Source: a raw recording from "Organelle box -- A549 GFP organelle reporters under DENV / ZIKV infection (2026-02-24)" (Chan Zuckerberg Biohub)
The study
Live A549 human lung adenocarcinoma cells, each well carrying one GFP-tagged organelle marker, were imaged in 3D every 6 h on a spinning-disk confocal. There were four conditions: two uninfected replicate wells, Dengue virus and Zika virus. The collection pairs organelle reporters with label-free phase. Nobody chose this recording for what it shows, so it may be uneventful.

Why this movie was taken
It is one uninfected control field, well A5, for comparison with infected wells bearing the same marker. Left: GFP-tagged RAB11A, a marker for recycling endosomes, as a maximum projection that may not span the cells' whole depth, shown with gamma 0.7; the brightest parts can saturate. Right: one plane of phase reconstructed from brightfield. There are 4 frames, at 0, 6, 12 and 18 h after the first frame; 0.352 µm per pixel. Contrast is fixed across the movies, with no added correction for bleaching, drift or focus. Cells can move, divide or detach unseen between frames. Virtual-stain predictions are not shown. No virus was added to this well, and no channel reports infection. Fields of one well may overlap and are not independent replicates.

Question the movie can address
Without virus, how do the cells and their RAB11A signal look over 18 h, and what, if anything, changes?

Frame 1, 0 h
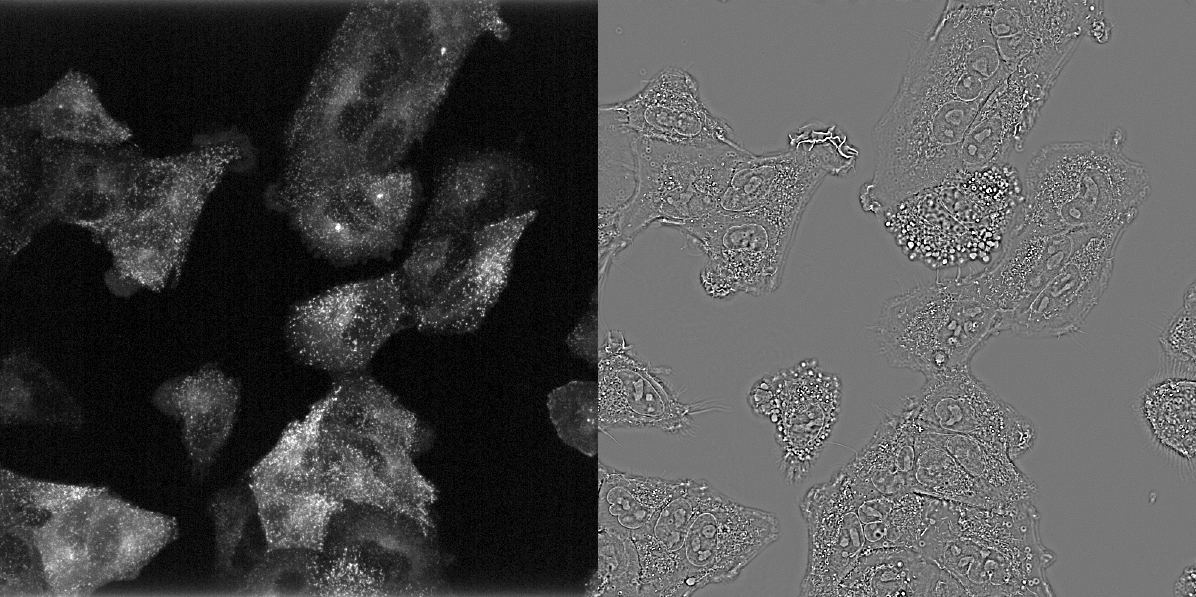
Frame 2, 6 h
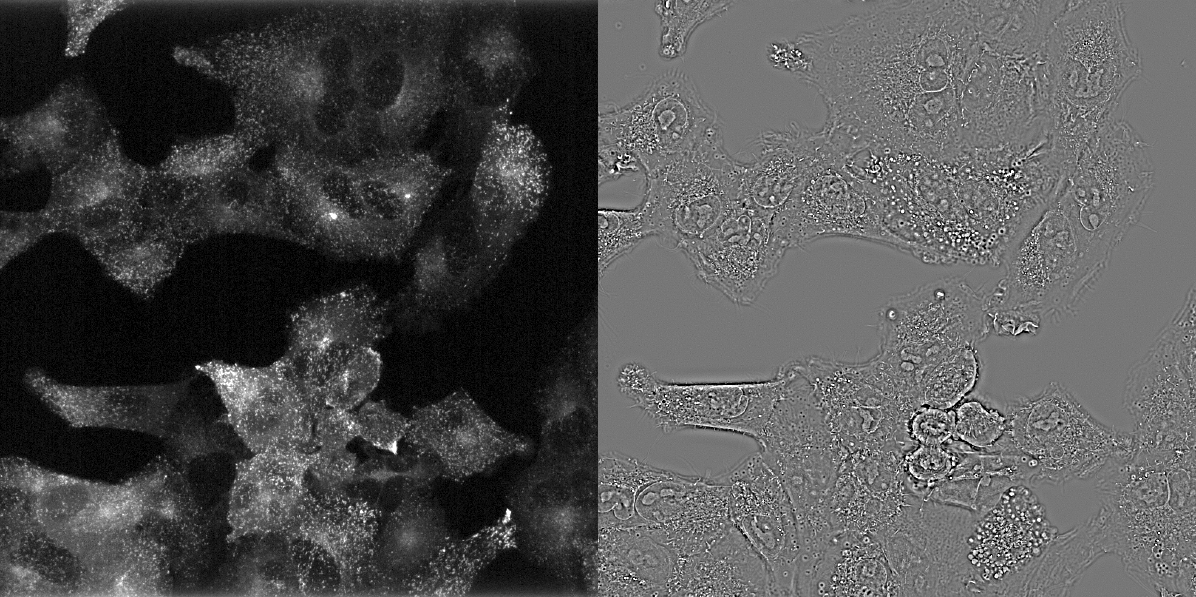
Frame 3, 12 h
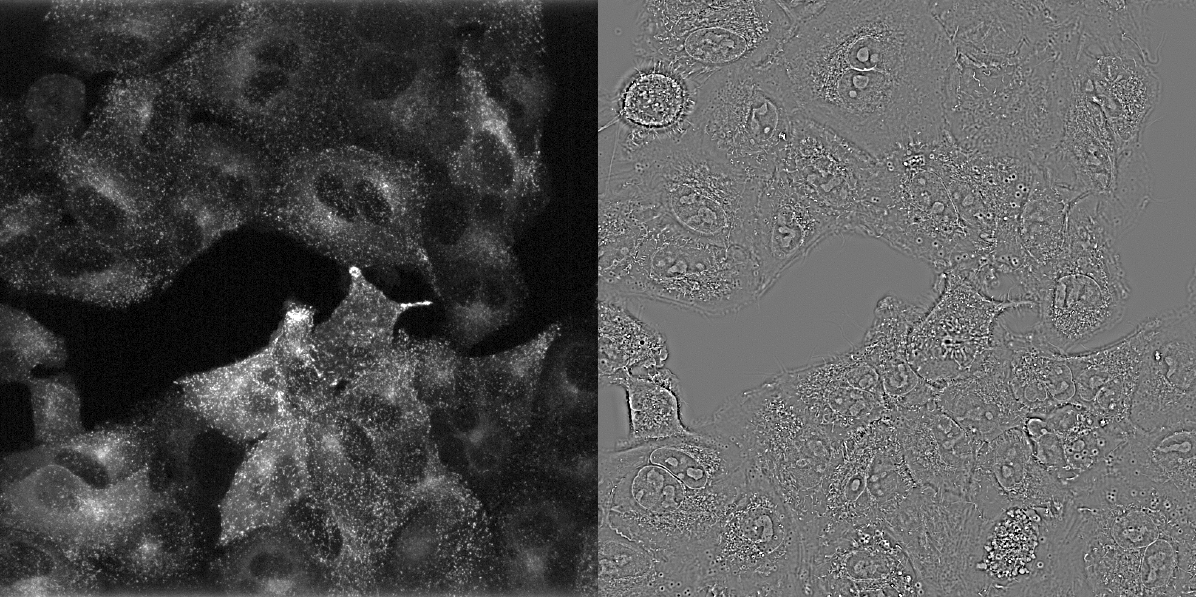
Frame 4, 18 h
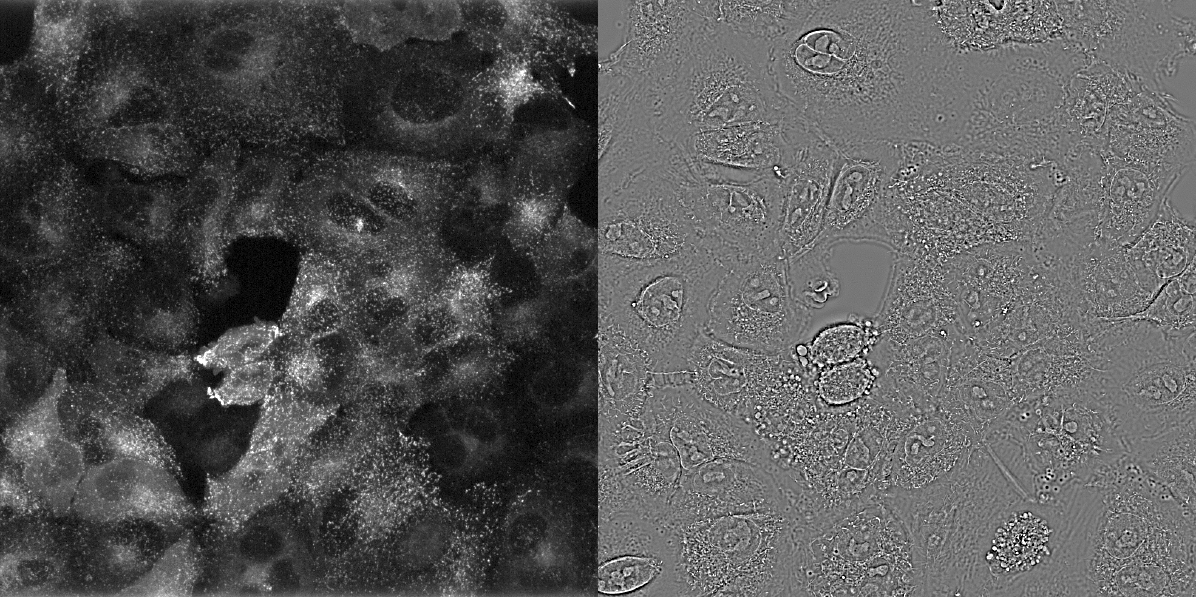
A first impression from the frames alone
Paired juxtanuclear RAB11A foci loosen, then one compact focus is seen again. At 0 and 6 h an exceptionally bright RAB11A focus lies beside each of the two nuclei. At 12 h there are broader, weaker juxtanuclear patches, and at 18 h one compact focus. Other work places RAB11A compartments around centrosomes, so the cell may keep two pericentrosomal pools that disperse as it spreads and later merge or re-cluster. Tagged-protein aggregates, or foci hidden by a partial-depth projection, could look the same.

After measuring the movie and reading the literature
Two bright recycling spots vary; no visible merging
In one uninfected lung cancer cell, or a pair of sister cells, each of two nuclei had its own bright spot of recycling membranes; one spot was weaker in one of four images and a spot just as bright lay near the same nucleus six hours later, with no sign that the two had merged.

No test here can show that the foci sit at centrosomes, that this is one binucleate cell, or that the 18 h spot is an earlier focus: there is no centrosome marker, no stack, and nothing between frames. What follows concerns one two-nucleus cell or sister pair in four frames.

RAB11A marks recycling endosomes, which are known to associate with the interphase centrosome (PMC8933627). The first reader saw a focus beside each nucleus at 0 and 6 h, thought both loosened at 12 h, and proposed later merging or re-clustering.

The early foci are real: both are present in 2 of 2 early frames and well above positions inside their own pools. At 12 h the left core drops from 24.1 to 8.2, only modestly above its in-pool maximum of 5.3. The right falls just from 16.0 to 12.9, so 1 of 2 clearly loosened. At 18 h a spot of flux 23.0 overlies the left nucleus rim. The right focus is weaker (9.1, in-pool maximum 6.7) but still there, which speaks against merging. Capping the bright pixels keeps the left pattern and shrinks the right one. Pool-level signal is roughly steady, but the left value at 18 h is 123 or 90 depending on where it is centred.

Is it one cell? A line between the nuclei exceeds randomly placed searched lines at 18 h (0 of 137), is suggestive at 0 h (3 of 135), and is not distinguished at 6 or 12 h. Sister cells therefore remain possible but unproven.

Compact juxtanuclear foci occur in 5 of 5 other movies, uninfected and infected. Matched by eye, one two-nucleus cell in the Dengue field holds one focus in 3 of 3 frames, and one cell in another A5 field gains a marked focus between 0 and 6 h. The paired sequence was not noticed again, but cells were not systematically tracked.

The projection could produce the 12 h weakening if the focus left the imaged depth, and could lay an unrelated object over the nucleus at 18 h. Constant GFP texture argues against general GFP defocus, not against this; phase contrast in the cell did fall by 12 h. Fixed display contrast saturates the early cores. The 18 h spot also lacks the haze of the early foci, so an aggregate is possible.

The best account is ordinary recycling pools sampled at different compactness or depth. The nearest paper opened, PMC8933627, already images Rab11 at both daughter centrosomes. No paper accompanies the record. What is left as new is a six-hourly sequence in one cell, too little to claim independent regulation.

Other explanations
Probabilities overlap; they are not exclusive. (1) The left focus left the projected depth at 12 h, about 30%: the projection may be partial and the 18 h spot overlies the nucleus. In-plane blurring by 3-4 px would reproduce the weak core. GFP fine texture was constant (0.110, 0.111, 0.110, 0.107), which argues against general GFP defocus only; phase contrast in the box fell from 48.3 and 41.8 to 32.4 and 34.8, which may reflect fewer granules or a changed plane and is not excluded. (2) Real loosening and re-formation of the left pool, about 30%. (3) Two sister cells rather than one binucleate cell, about 40%: one pool on the outer side of each nucleus and a line clearly above the null at 18 h only; against, a common outline and no line followed beyond the nuclei. (4) The 18 h spot is another object (aggregate, autofluorescent body, overlying material), about 30%: it lacks haze, and a bright non-juxtanuclear speck occurs at 0 h at (443,50). (5) Merging, about 5%: the right focus remains, though weaker (9.1). (6) Noise or display artefact making the 0-6 h foci, under 3%; for the weak 12 h left and 18 h right cores, chance is less firmly excluded.

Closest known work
Nearest: PMC8933627 (opened at selected passages): states that Rab11 recycling endosomes localise to mother-centriole appendages of interphase centrosomes (citing Hehnly 2012), and images Rab11 at both daughter-cell centrosomes before abscission in HeLa and zebrafish; Rab11 loss raises binucleation. Same: a Rab11 pool at each of two centrosomes, with asymmetry. Differs: centrosome markers, minute-scale imaging, pre-abscission cells. Left as new: only the 6 h-spaced sequence in one A549 two-nucleus cell. PMC3310825 (opened at selected passages): Rab11-FIP3 redistribution through the cell cycle; cites a Rab11-positive pericentrosomal compartment in interphase. PMC5918241 (opened at selected passages): centrosomes split and re-merge in interphase; the passages read do not concern Rab11. PMC4648529 (abstract opening only): influenza induces a pericentrosomal Rab11a compartment; this well is uninfected.

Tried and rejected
Merging as the favoured reading. My earlier statement that an internuclear line is present in GFP at all four times: withdrawn, since against a searched null it stands out only at 18 h and is suggestive at 0 h. My earlier null excluding the pools: replaced by an in-pool null. My earlier use of GFP texture to make defocus unlikely: narrowed, because phase contrast changed. Oriented line filter: GFP shows an internuclear segment, phase too noisy. Automated foci counts in six movies also pick cell edges and processes, so are not used as rates. Nuclear-centre minima: too noisy at 0 h.

